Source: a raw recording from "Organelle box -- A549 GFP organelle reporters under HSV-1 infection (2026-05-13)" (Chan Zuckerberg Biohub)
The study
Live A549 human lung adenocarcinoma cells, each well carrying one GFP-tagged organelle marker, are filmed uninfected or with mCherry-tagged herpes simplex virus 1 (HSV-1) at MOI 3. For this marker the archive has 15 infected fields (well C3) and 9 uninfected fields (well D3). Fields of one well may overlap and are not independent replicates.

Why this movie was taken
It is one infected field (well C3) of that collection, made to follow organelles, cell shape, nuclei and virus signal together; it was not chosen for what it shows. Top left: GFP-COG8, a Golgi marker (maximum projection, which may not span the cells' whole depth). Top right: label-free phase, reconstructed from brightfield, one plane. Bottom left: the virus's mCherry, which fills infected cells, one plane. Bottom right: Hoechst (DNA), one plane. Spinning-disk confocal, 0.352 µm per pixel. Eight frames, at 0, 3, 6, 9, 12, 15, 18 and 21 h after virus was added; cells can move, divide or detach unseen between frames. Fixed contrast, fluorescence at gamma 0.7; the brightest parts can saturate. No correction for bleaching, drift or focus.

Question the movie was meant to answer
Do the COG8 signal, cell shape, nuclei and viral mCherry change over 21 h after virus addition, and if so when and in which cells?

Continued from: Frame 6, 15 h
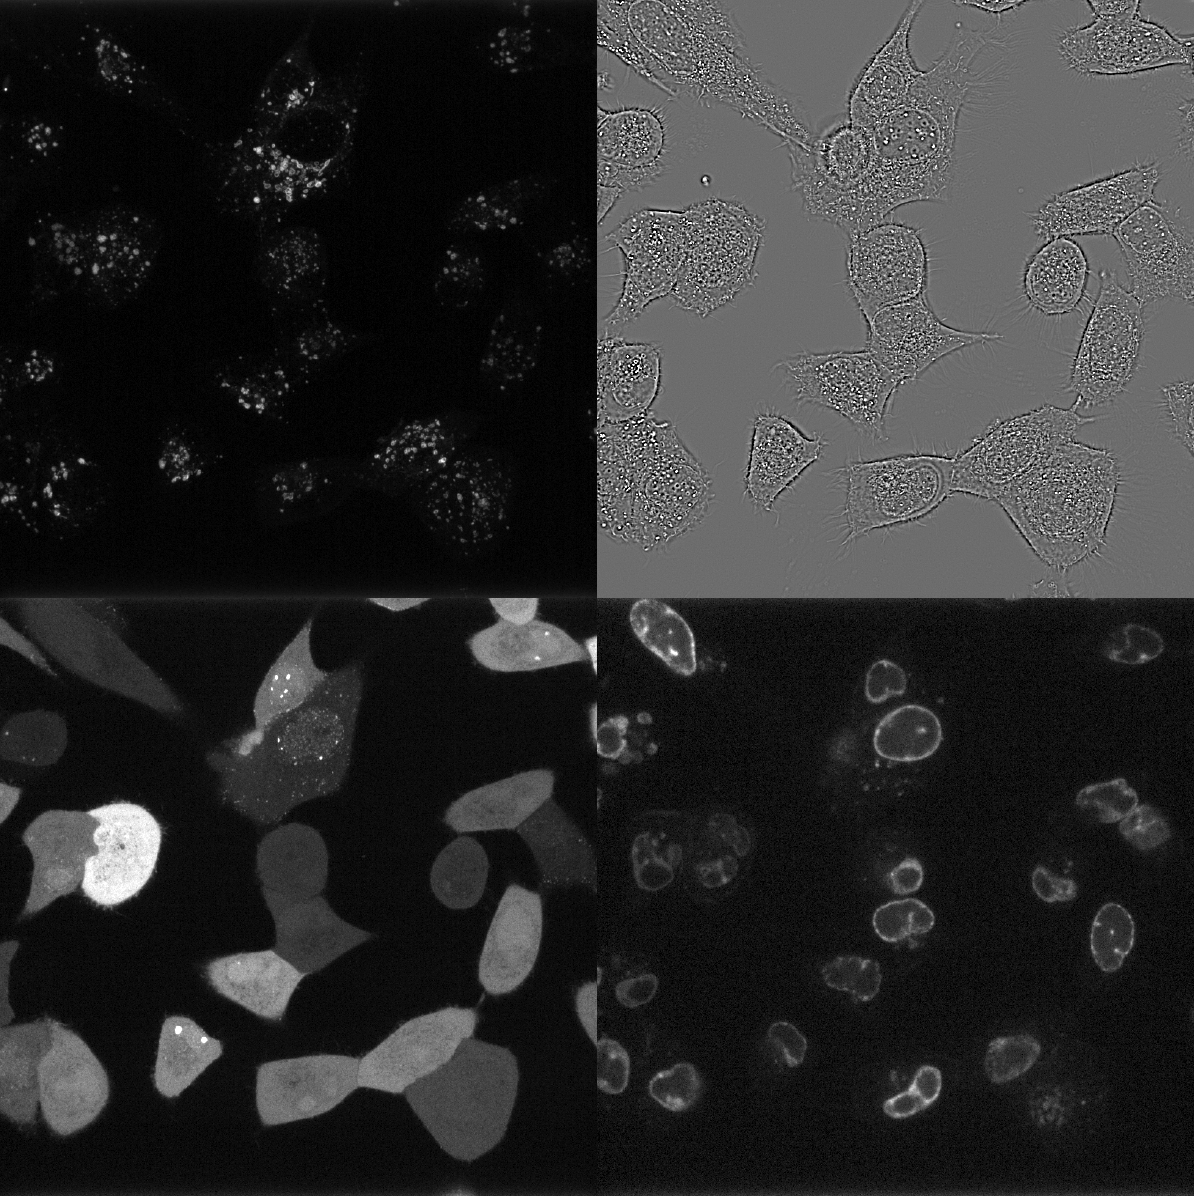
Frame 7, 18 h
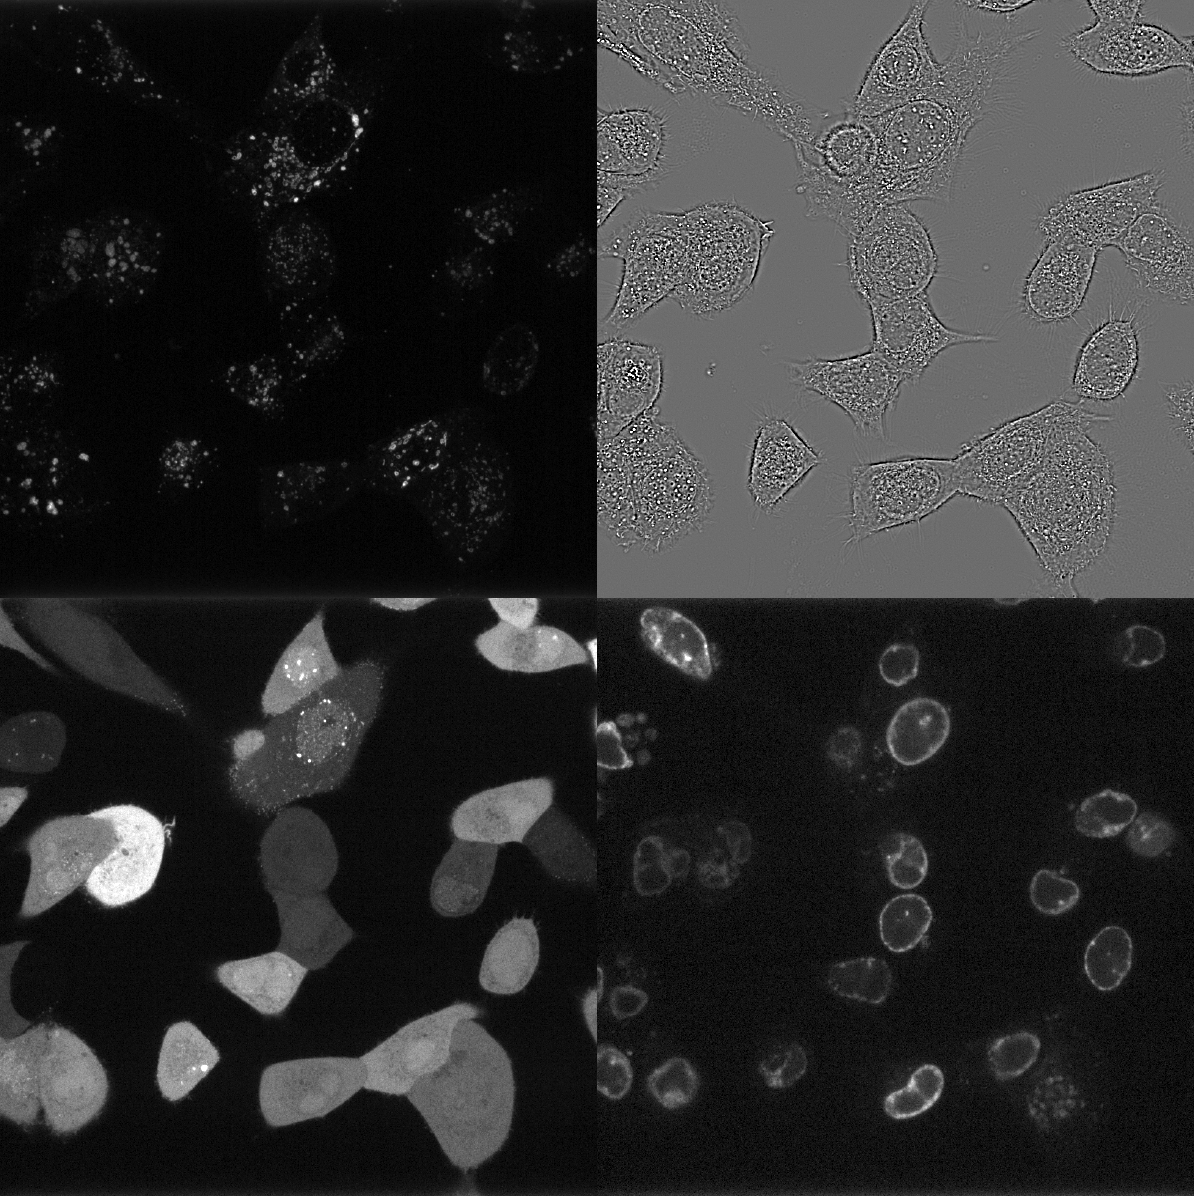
The infection keeps progressing inside cells that mostly remain attached. In the large upper cell, mCherry puncta have multiplied and brightened within and around the cleared nucleus and persist along the cell margin; a few have now gathered at the tip of the large upper-left cell. Viral assemblies carrying the reporter could produce this pattern, but so could reporter aggregates or vesicles. Its spindle-shaped neighbour has gained nuclear spots, whereas the triangular cell's large spots have shrunk, so these assemblies can turn over or move out of the plane.

The granular left-edge cell, with its cleared nucleus and scattered Golgi, now shows a very faint mCherry fill against the empty background beside it, which supports slow or weak infection rather than stress alone.

Several central and right-hand nuclei have smoother, rounder Hoechst rims, probably as replication compartments fill them, although focus may contribute.

On the right, one cell loses most COG8 puncta, leaving a faint rim, as it contracts and separates from the cells below. Its rounded neighbour instead elongates and brightens.

The rounded cell against the upper cell again shows mCherry and a faint nucleus, making the leakage suggested at 15 h unlikely.

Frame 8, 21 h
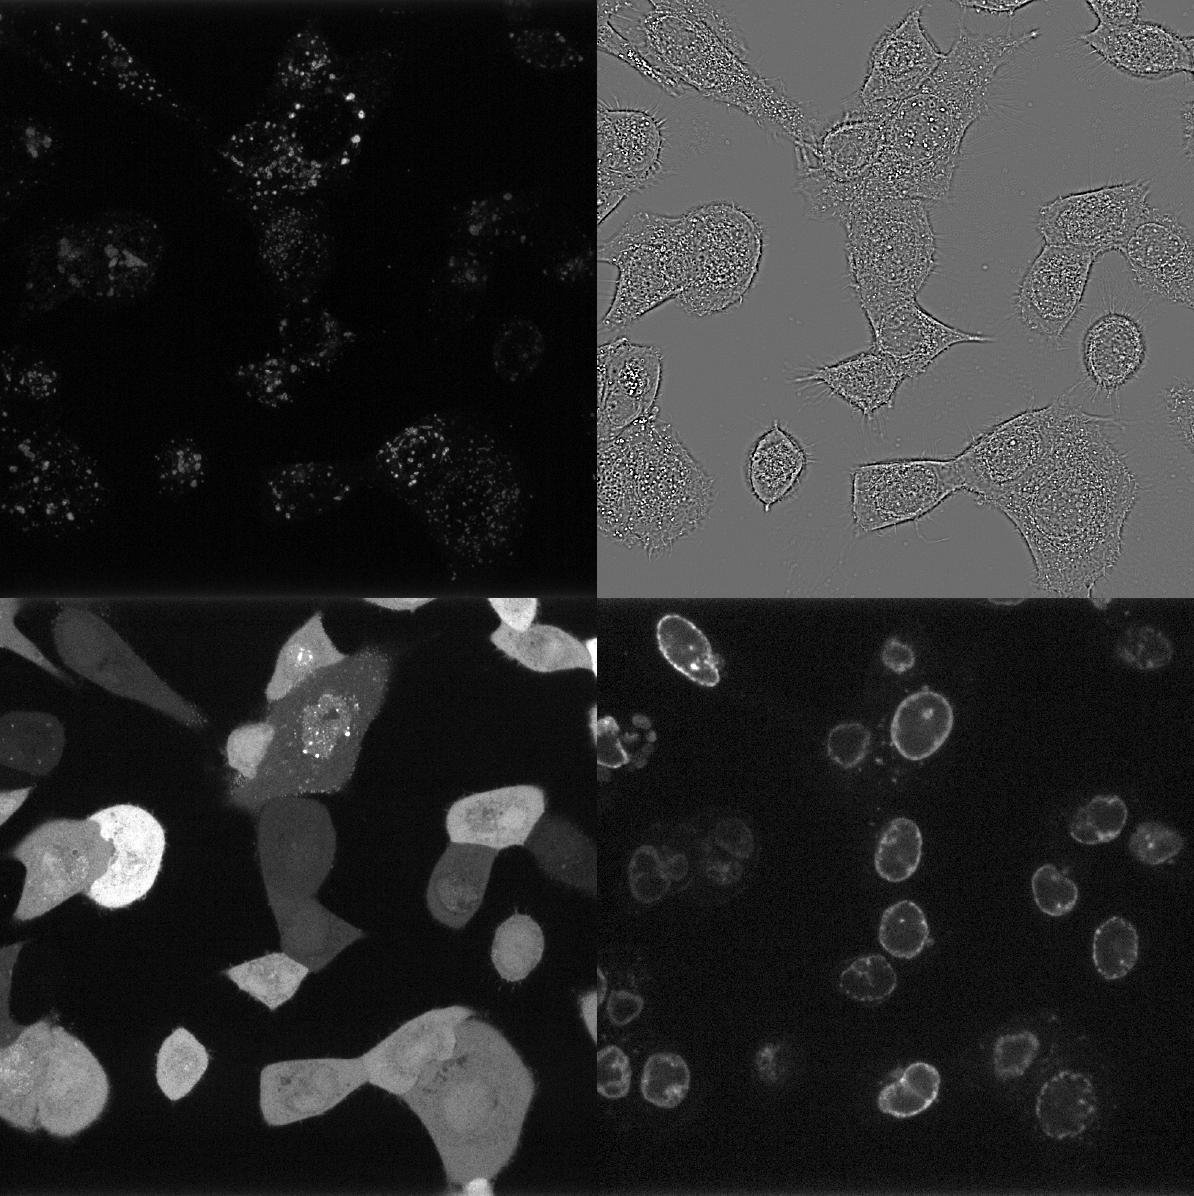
By 21 h the infection is late in nearly every cell, yet none in view has visibly lysed, and reporter-filled cells keep their mCherry. Chromatin is still being reorganised: the large upper-left nucleus has changed from clumped Hoechst to a mostly smooth rim around a dark interior, and the large lower-right nucleus shows a beaded rim, though focus may explain part of the latter.

The Golgi has not reassembled. COG8 remains as puncta, finest in the large lower-right cell, while the large upper cell keeps a few rounded bodies along its nucleus, probably swollen remnants. In the brightest, paired-nuclei cell, several bodies have instead merged into a larger irregular patch, so late remnants can also coalesce. The isolated right-hand cell stays nearly devoid of puncta and has rounded further, so its loss at 18 h was not momentary.

Shape still diverges: the triangular cell has shrunk to a lens and lost its bright mCherry spot, whereas the rounded cell against the upper cell has broadened and the central cell has flattened. The granular left-edge cell is now faintly filled with mCherry, at about 1% of the level in the isolated right-hand cell, yet its nucleus is cleared and its Golgi scattered. Reporter level is therefore a poor guide to how far infection has changed a cell.

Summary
HSV-1 replicates its DNA in the nucleus and, from other work, borrows trans-Golgi or endosomal membranes to envelope capsids. These A549 cells began with compact or ribbon-like COG8-marked Golgi, intact chromatin and no visible mCherry. By 3 h some cells had retracted and drawn the Golgi together, with mCherry barely detectable in two. At 6 h mCherry was strong in a few cells, several nuclei had marginal Hoechst around dark interiors, probably growing replication compartments, and Golgi in the brightest cells was scattering. Many cells had rounded, and cell cover fell from about 75% of the field at 0 h to 55%. By 9 to 12 h expression reached nearly every cell, on unequal schedules, and most Golgi had fragmented; mCherry puncta appeared from 9 h. From 12 to 21 h nuclear rims became smoother in several cells and the large lower-right cell's Golgi broke into fine puncta. Several rounded cells spread again, but cover recovered only to about 57%. None visibly lysed, and about 21 to 23 nuclei were detected throughout, with no division seen. In uninfected fields nuclear counts rose by about half or more, with occasional mitoses.

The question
Yes, all four change. mCherry is absent at 0 h, barely visible at 3 h, clear in a few cells at 6 h and in nearly all by 12 h; one left-edge cell is only faintly positive from 18 h. Nuclear clearing is visible at 6 h and widespread by 12 h. COG8 compacts in some cells at 3 h, fragments from 6 h and remains dispersed at 21 h. Rounding peaks around 6 h and then partly reverses, without tracking mCherry. The three uninfected fields examined, from another well, kept compact or ribbon Golgi, filled in their gaps and showed no mCherry, and in those viewed nuclei stayed evenly stained. Two other fields of the infected well repeated the retraction and Golgi breakup. Ordinary motility, culture time and imaging alone are therefore unlikely explanations for Golgi breakup, nuclear clearing and retraction. COG8 dimming is less specific, since signal per nucleus also fell by roughly 40 to 50% in two uninfected fields against about 60% here. One well per condition still limits the comparison.

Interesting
1. Nuclear clearing was already plain when mCherry was barely detectable, in the right-edge cell at 6 h, the upper-left cell at 9 h and the left-edge cell at 15 h; the last reached only about 1% of the isolated right-hand cell's mCherry by 21 h. The reporter may lag, or be expressed weakly in some infected cells. The mismatch is fairly clear; 3 h steps cannot give the order. Frequent imaging, then staining the same cells for ICP4 and ICP8, with and without a viral polymerase inhibitor, would test it.

2. Some cells that rounded by 6 h spread again by 12 to 21 h despite infection, so rounding here was not terminal. The uninfected fields did not round together, which favours a viral effect, although exposure to the inoculum itself is not excluded. Mock-treated and UV-inactivated virus controls, filmed every few minutes, would separate these.

3. mCherry puncta began at 9 h over some nuclei, coarsened by 12 h, and later filled the large upper cell's nuclear region, while COG8 formed rounded bodies beside that nucleus from 18 h. These may be viral or reporter assemblies and swollen Golgi remnants; confidence is low, as mCherry is one plane and COG8 a projection. Z-stacks with capsid, lamin and trans-Golgi staining, followed by correlative electron microscopy, would identify them.

